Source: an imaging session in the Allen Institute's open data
# Somatostatin cells that work when the screen is empty

Somatostatin (Sst) interneurons in visual cortex are known for responding to large, high-contrast patterns. In this mouse, 50 of 119 active Sst-labelled cells did so. Another 33 did the opposite. As a group they were busy for minutes on end while the animal ran in front of a plain grey screen, and a strong grating removed about nine tenths of their activity. Nearly all of them lay within 200 µm of the surface, and they produced most of the largest calcium signals in the recording.

The upper cortex of this animal therefore had active Sst cells whether the scene was strong or empty. Contrast decided which cells were active, and running raised the activity of whichever group had its turn.

## The circuit and the experiment

Other work has established the basic wiring. Sst cells collect excitation from nearby pyramidal cells and return inhibition to their dendrites. They also inhibit other interneurons, but rarely one another (Pfeffer et al., 2013). They and the VIP interneurons inhibit each other, and the two classes have opposite tastes: VIP cells respond to faint gratings and Sst cells to strong ones (Millman et al., 2020). That study sampled its Sst cells in layer 4. The present recording starts much closer to the surface.

A five-month-old male mouse, carrying the calcium indicator GCaMP6f in its Sst lineage, watched drifting gratings for about an hour with no task or reward. Each grating lasted two seconds, moved in one of eight directions (0° is assumed to be front-to-back) and was followed by one second of grey. Two blocks varied contrast from 5 to 80% at a drift rate of 1 Hz. They alternated with two blocks that varied drift rate from 1 to 15 Hz at 80% contrast. There were 1,094 gratings, 26 blank trials and six minutes of unbroken grey in the middle. The mouse ran for 84% of the session, typically at 31 cm/s.

Eight planes in a 400 µm wide patch of primary visual cortex, at nominal depths of 69 to 299 µm, were each imaged about eleven times a second. Counting cells seen in several planes only once, they held 184 cell bodies. Of these, 65 were nearly silent or too dim to read and are left aside. Activity is given as ΔF/F, the percentage rise in fluorescence above baseline. A "strong grating" below means 80% contrast at 1 Hz.

## Two groups divide the contrast range

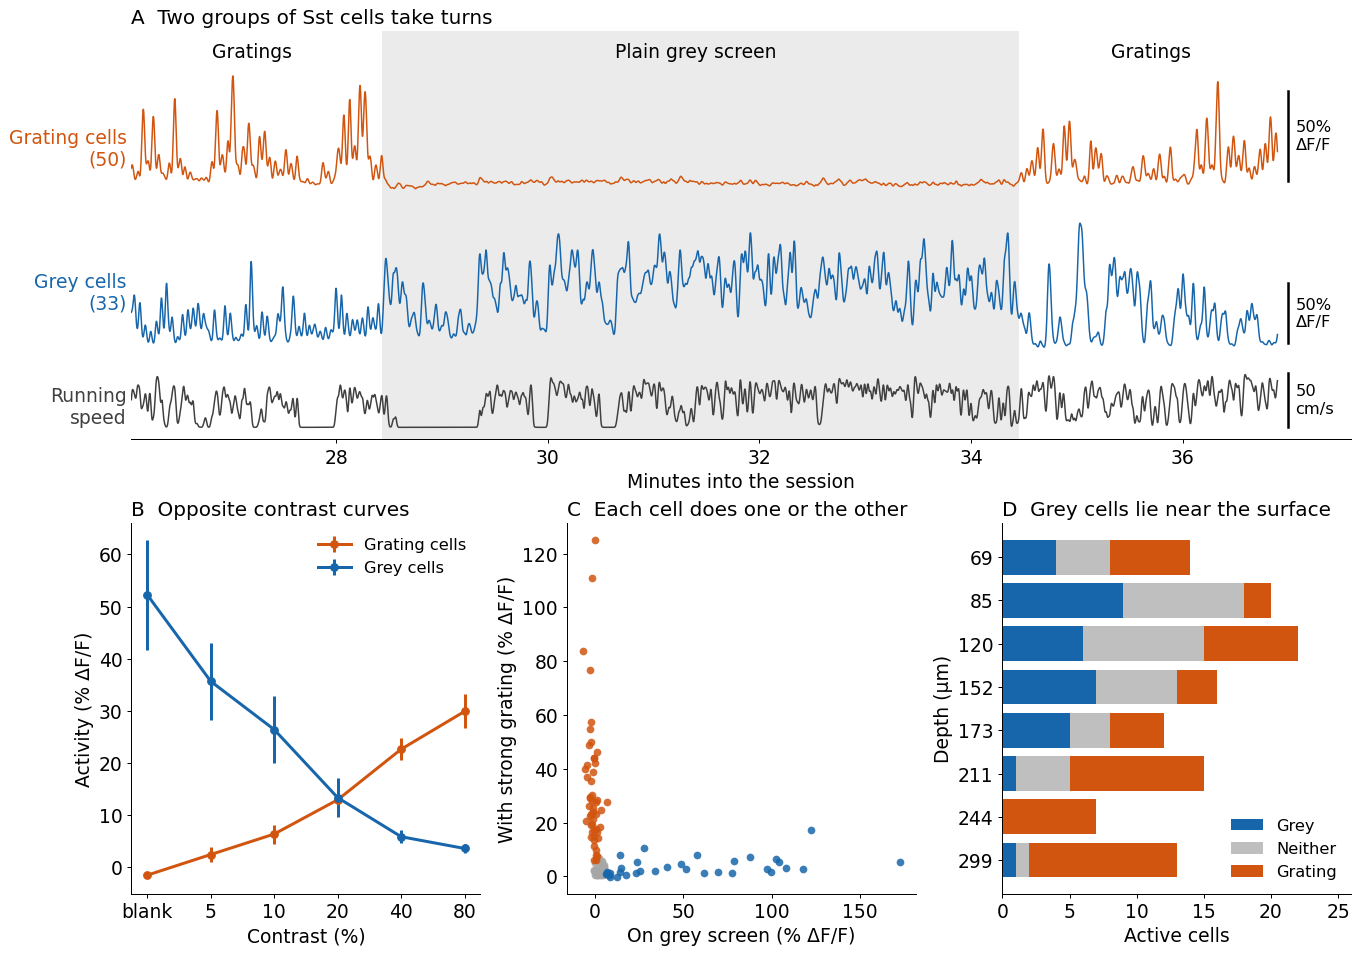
**1. Sst cells split into grating cells and grey cells, and depth shifts the mix.** With the mouse running, the 50 grating cells went from about zero on grey to 32% ΔF/F during a strong grating. The 33 grey cells went from 53% to 4%, a median drop of 93%. Their individual levels on grey ranged from under 10% to over 150%. The two average contrast curves crossed near 20% contrast (panel B). No cell was strongly active in both conditions, and the remaining 36 active cells did little in either (panel C).

The grey group's activity was sustained, and much more than a brief rebound from the last stimulus. During running it averaged 56, 58 and 52% ΔF/F over the three successive thirds of the long grey period. Single cells were active in repeated bursts, and five stayed nearly silent for the first minute and a half. Grey cells also gave 17 of the 20 largest peak signals.

The split held on fresh trials. Of cells sorted using only the first half of the gratings, all 51 grating cells and 33 of 34 grey cells kept their sign when later gratings were compared with blanks. The suppression belonged to the cells themselves, since 30 of the 33 dimmed even before any correction for the glow of surrounding tissue. It was just as deep on trials when the mouse kept up its speed.

Above 200 µm, a boundary chosen by eye, grey cells made up 31 of 84 active cells (37%) and outnumbered the 22 grating cells. Below it they were 2 of 35 (6%), while grating cells made up 80% (panel D). Deep cells are harder to see, but that should hide the grating cells first, because their signals were smaller.

One explanation is that Sst cells mirror the pyramidal cells around them. Pyramidal cells that prefer low contrast are common in layer 2/3, fewer in layer 4 and scarce below it (Millman et al., 2020). An upper Sst cell fed by such neighbours would lose its drive as contrast rose. Pyramidal cells were not recorded here, so this is a guess.

## What switches the grey cells off and on

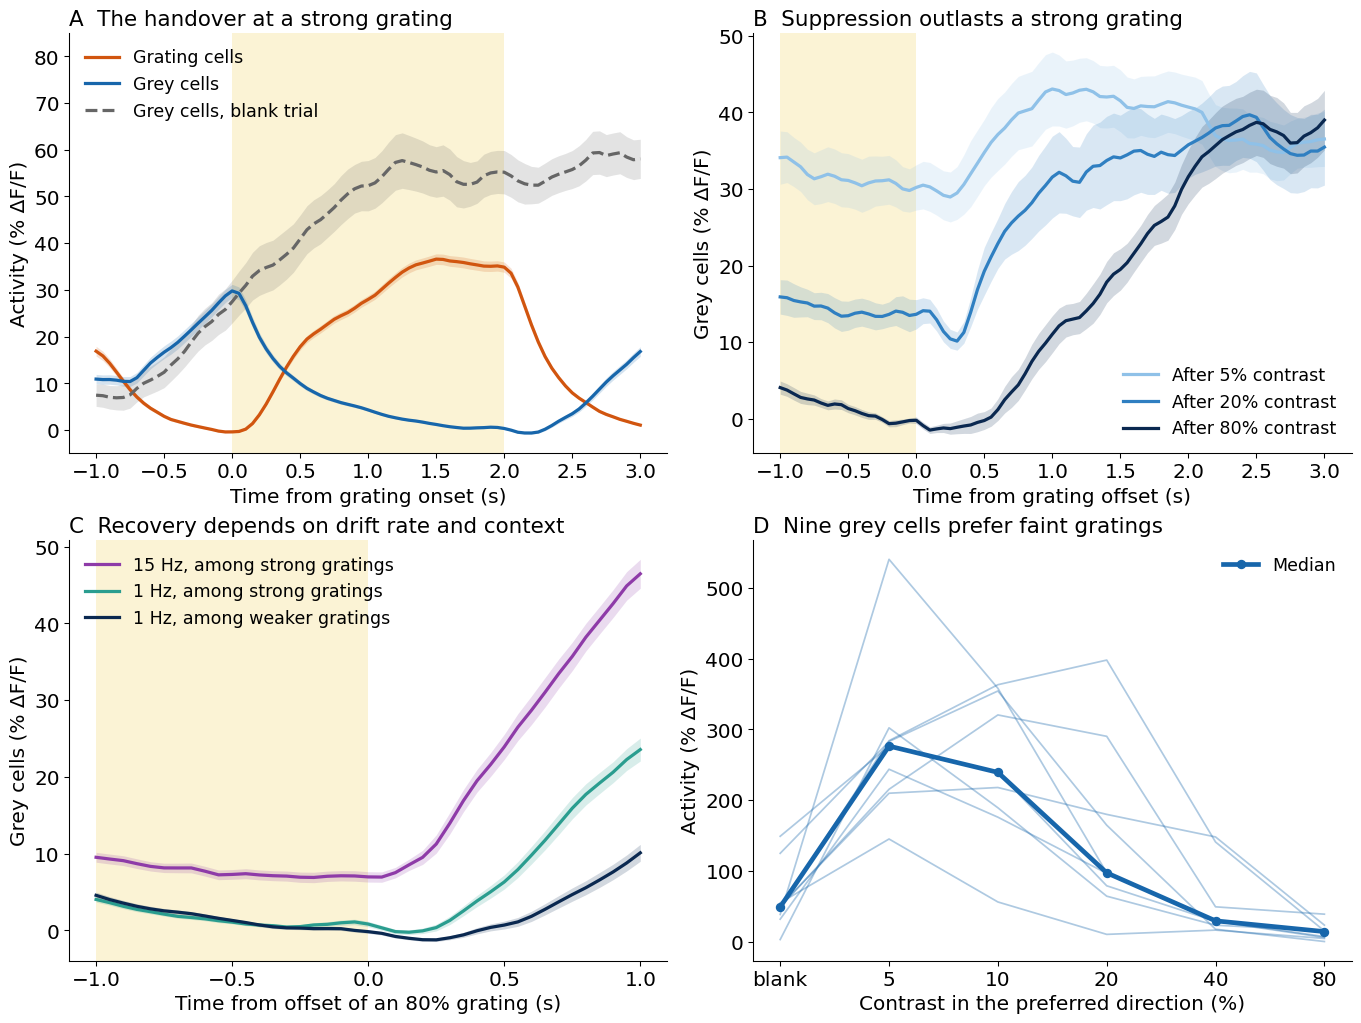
**2. Grey cells start to fall before grating cells get going.** Grey cells climbed during each one-second gap and began to fall within 0.1 s of the next strong grating (panel A; yellow marks the grating). Their signal halved in about 0.3 s. Grating cells faded at much the same rate when a stimulus ended, so the grey cells probably stopped firing almost at once. On blank trials they kept climbing, so the stimulus, not the rhythm of the trials, stopped them.

Grating cells began to rise roughly 50 ms after the grey cells began to fall. They then built up slowly, reaching half their peak at a median of 0.58 s. The middle 80% of them spanned 0.40 to 0.84 s, and they largely kept this order across the two halves of the session (rank correlation 0.76). Such a slow build-up suits the facilitating excitatory synapses that Sst cells are known to receive, although the indicator adds its own delay.

It is tempting to think that grating cells inhibit grey cells, and one result points that way. At 10–20% contrast, a trial with an unusually large grating-cell response tended to have a small grey-cell response (correlation −0.28 over 181 trials, allowing for stimulus and running). That link was weak without the correction for background glow. It disappeared at 80% contrast, where grey cells were nearly silent anyway.

The 50 ms lead is shorter than one imaging frame and settles little, but faster gratings argue against direct inhibition as the main cause. At 4 Hz the grey cells lost about 40% of their signal in the first quarter of a second, when the grating cells had barely stirred. The grating cells then gave less than a third of their 1 Hz response, yet the grey cells stayed down at 5% ΔF/F. Something earlier and less selective probably does the silencing. Fast parvalbumin interneurons, acting on the grey cells or on their excitatory sources, are a reasonable guess.

**3. Grey cells carry a trace of what was just seen.** In the last 0.4 s of the gap, when the screen was always the same grey, they averaged 46% ΔF/F after a 5% contrast grating and only 6% after a strong one. This ordering held in 32 of 33 cells. When the next stimulus was blank or very faint, the after-effect of a strong grating could be followed for about two seconds (panel B).

Recovery also depended on the longer history. After the very same strong grating, grey cells reached 6% ΔF/F in blocks of mostly weaker gratings, but 17% in blocks where every grating had high contrast (panel C). The difference appeared in 27 of 33 cells, recurred in both halves of the session and survived matching for running speed. Grating cells responded equally in the two settings, at 30 and 31% ΔF/F, so their response size cannot explain it.

A few cells rebounded strongly after fast motion. After a 15 Hz grating the group reached 38% ΔF/F, more than twice its level after 1 Hz in the same blocks but still short of its level on steady grey. Seventeen cells increased and three decreased, but five supplied four fifths of the rise and the median cell gained only three percentage points.

A plausible mechanism for the block difference is contrast adaptation in the pathway that suppresses these cells. A steady diet of high contrast would tire that pathway and release them sooner, whereas an occasional strong grating would meet it fresh. The high-contrast blocks also held all the faster gratings, so drift rate could matter too.

**4. Some grey cells are selective detectors of faint patterns.** The falling average contrast curve hides nine grey cells that responded vigorously to 5–10% contrast in a particular direction (panel D). On trials not used to choose that direction, their median response was 258% ΔF/F. The same cells gave 58% on grey and only 14% for the same direction at 80% contrast. Each kept its own preferred direction across two blocks that began half an hour apart. Six cells outside the grey group also preferred faint gratings.

A liking for low contrast recalls VIP cells, but there is a difference. VIP cells almost all prefer front-to-back motion or a neighbouring direction (Millman et al., 2020). These nine were spread over six directions, and none had front-to-back as its best. The typical grey cell, though, was no more selective among faint gratings than the typical grating cell was among strong ones.

Grey cells were rather independent of one another. For repeats of the same 10–20% contrast grating, pairs of grating cells fluctuated together with a mean correlation of 0.22, against 0.04 for pairs of grey cells. Grating cells may draw on a large common pool of input, while each grey cell may listen to a small, private set of pyramidal cells. Part of the activity on "grey" might even be a response to faint features of the screen or its edges.

## What the grating cells prefer

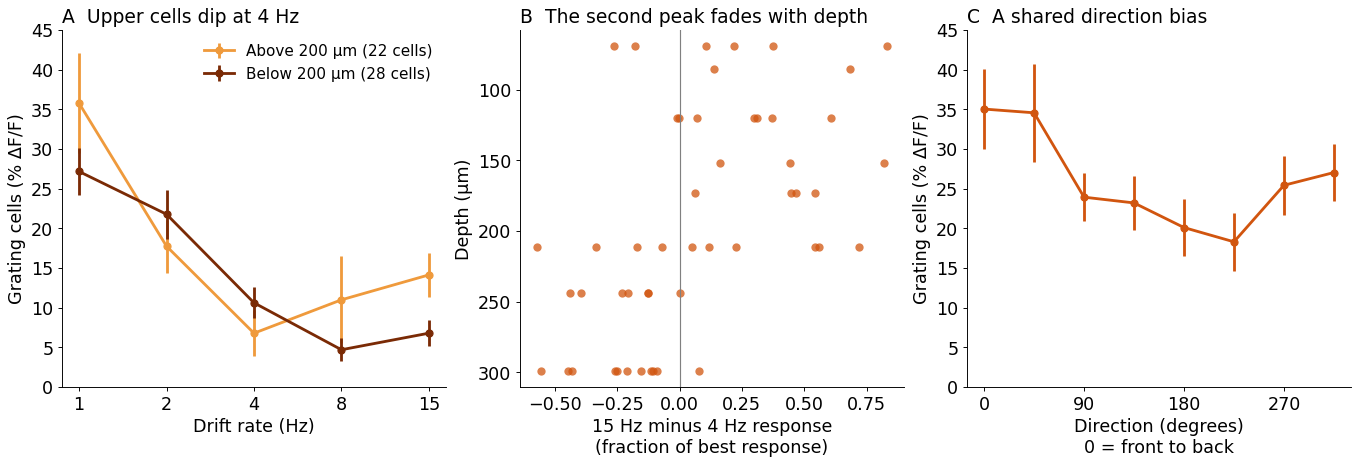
**5. Upper grating cells respond to slow and very fast motion, with a gap between.** Forty of the 50 grating cells responded best at the slowest rate, 1 Hz. But 22 had a tuning curve with two peaks. They averaged 30% ΔF/F at 1 Hz, fell to 3% at 4 Hz, and rose again to 14% at 15 Hz. This shape appeared in 16 of 22 grating cells above 200 µm and in only 6 of 28 below (panels A and B show all 50). Of the 18 cells that responded less at 15 Hz than at 4 Hz, 16 were deep.

The mouse ran faster during fast gratings, which could have produced a false second peak. Yet all 22 cells kept the peak at matched running speeds, and the surrounding tissue barely showed it. A cell's balance between 15 and 4 Hz was nearly identical in the two blocks (rank correlation 0.95). Six cells in the whole active population strongly favoured 8 or 15 Hz over slow drift, and all lay at 120 µm or shallower. Two of them were grey cells.

Two peaks suggest two inputs, a slow one that reaches Sst cells at every depth and a fast one that is concentrated near the surface. The peaks also differed in preferred direction, since the 15 Hz response was largest for vertical motion and the slow response was not. At 15 Hz the monitor moves the grating in quarter-cycle jumps, so any fast input may signal flicker as much as motion.

**6. Grating cells share a bias for front-to-back motion.** Most were broadly tuned, but their preferences leaned the same way (panel C). For slow gratings of 40–80% contrast, 44 of 50 responded more to front-to-back than to back-to-front motion, with averages of 35 and 20% ΔF/F. Half preferred front-to-back or one adjacent oblique, where an even spread would give a quarter. The bias was present in both halves of the session, and running speed was the same for the two opposite directions.

Front-to-back is the way the world flows past a running mouse, so these cells may apply extra inhibition to the motion that the animal itself normally causes. That is a guess. The earlier survey found varied direction preferences among Sst cells, and a single small patch of cortex could have a purely local bias.

## Running and braking

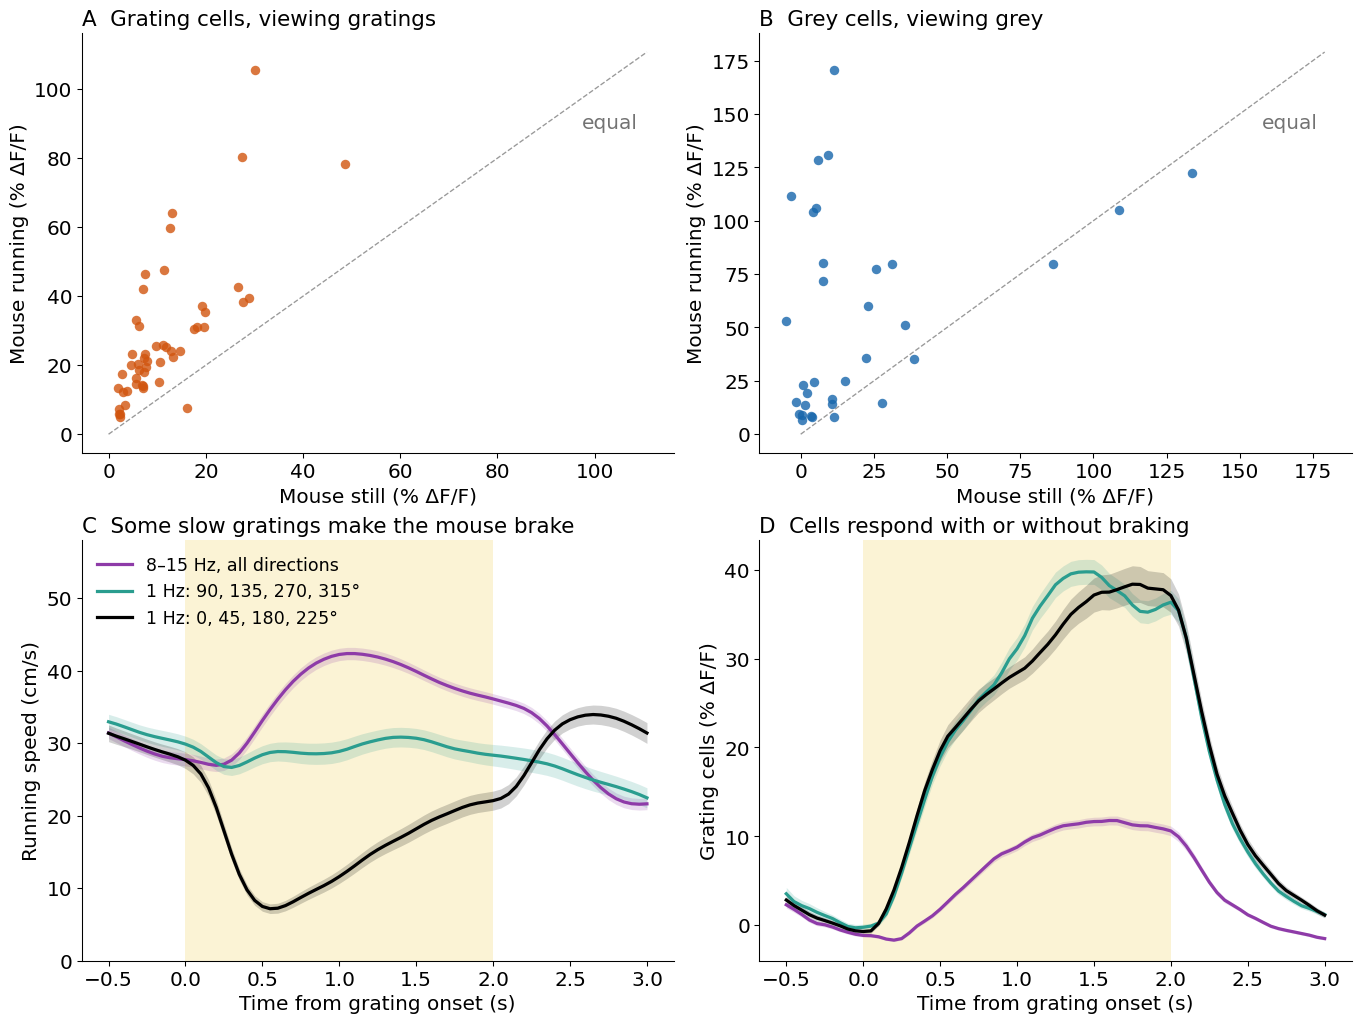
**7. Running amplifies each group in its own preferred condition.** For matched gratings, grating cells gave 11% ΔF/F on 33 trials when the mouse was still and 28% when it ran. Forty-nine of 50 increased, by a median factor of 2.6 (panel A). On grey, running moved the same cells by only one percentage point. For them, running multiplied a visual response and added almost nothing by itself.

Grey cells needed no pattern. On grey, running raised them from 19 to 55% ΔF/F (panel B). Eighteen increased by more than chance and one decreased, while three were highly active whether the mouse moved or not. The long grey period held only 55 seconds of stillness, mostly in its first minute. Two of the largest apparent gains belonged to late-starting cells that were silent during the early running too. But the gaps between gratings confirmed the group effect, with a rise from 12 to 26%. Inactive cells barely changed with running (median 0.3 percentage points), which argues against movement of the brain as the cause.

Neither group clearly anticipated the animal. Across 19 starts from rest, both rose within the first half second of movement. Neither rose reliably in the second before it, beyond what the stimulus explained. A small lead could have been missed with so few starts.

Running is known to raise Sst activity during visual stimulation and on a grey screen, though not in darkness (Pakan et al., 2016; Dipoppa et al., 2018). In this mouse the first two effects were carried largely by different cells. Both may reflect stronger excitation from an aroused cortex, outweighing any inhibition from VIP cells. Without a pupil measurement, arousal cannot be separated from locomotion.

**8. Certain gratings made the mouse brake, but the Sst response did not predict it.** Although nothing was asked of it, the mouse reacted to what it saw (panel C). Strong gratings moving along the horizontal axis or one of the two diagonals cut its speed from 30 to 9 cm/s, starting about 0.13 s after onset. Speed fell by more than half on 71 of 91 such trials, compared with 9 of 81 for the other four directions. The reaction did not habituate, occurring on 69% of these trials in the first half and 87% in the second. Fast gratings had the reverse effect and raised speed from 29 to 40 cm/s.

Slow, strong gratings thus both drove the grating cells and slowed the mouse, which might suggest that one causes the other. The details say otherwise. Grating cells responded equally on average to the braking and non-braking directions, at 31 and 33% ΔF/F (panel D), and the braking set included both their best and worst directions. Activity in the half second before the grating said little about the coming change in speed, in either group (correlations −0.03 and −0.11 over 339 trials). For a given stimulus, harder braking went with a smaller grating-cell response (correlation 0.36 between speed change and activity), as expected if the cells follow locomotion.

Sudden light can halt a running mouse through a pathway from visual cortex to the superior colliculus (Liang et al., 2015). A similar reflex may be at work here, but the average activity of these Sst cells does not appear to decide when it fires.

## What remains open

These results come from one patch of cortex in one unusually keen runner. A mouse that mostly sat still would probably have shown weaker grey cells. They may also be uncommon elsewhere: a survey of similar depths found that Sst cells responding to gratings were almost always excited (Bugeon et al., 2022).

Their identity is the main open question. This mouse line also labels some parvalbumin cells, about 3% of labelled cells in layer 2/3 of visual cortex and 6–10% in most other places (Hu et al., 2013). That is too few to explain 33 of 184 cells, unless mislabelling was unusually common in this animal. The grey cells could be a molecular subtype of Sst cell. Bugeon and colleagues found no significant differences in visual response between Sst types, but on a grey screen one type was more active during running and another at rest. Grey cells may instead be ordinary Sst cells with unusual inputs.

If they inhibit dendrites as other Sst cells do, then a rise in contrast does more than add inhibition to the upper cortex. Within about half a second it hands that inhibition from cells that burst largely independently to a group that fluctuates more in step.

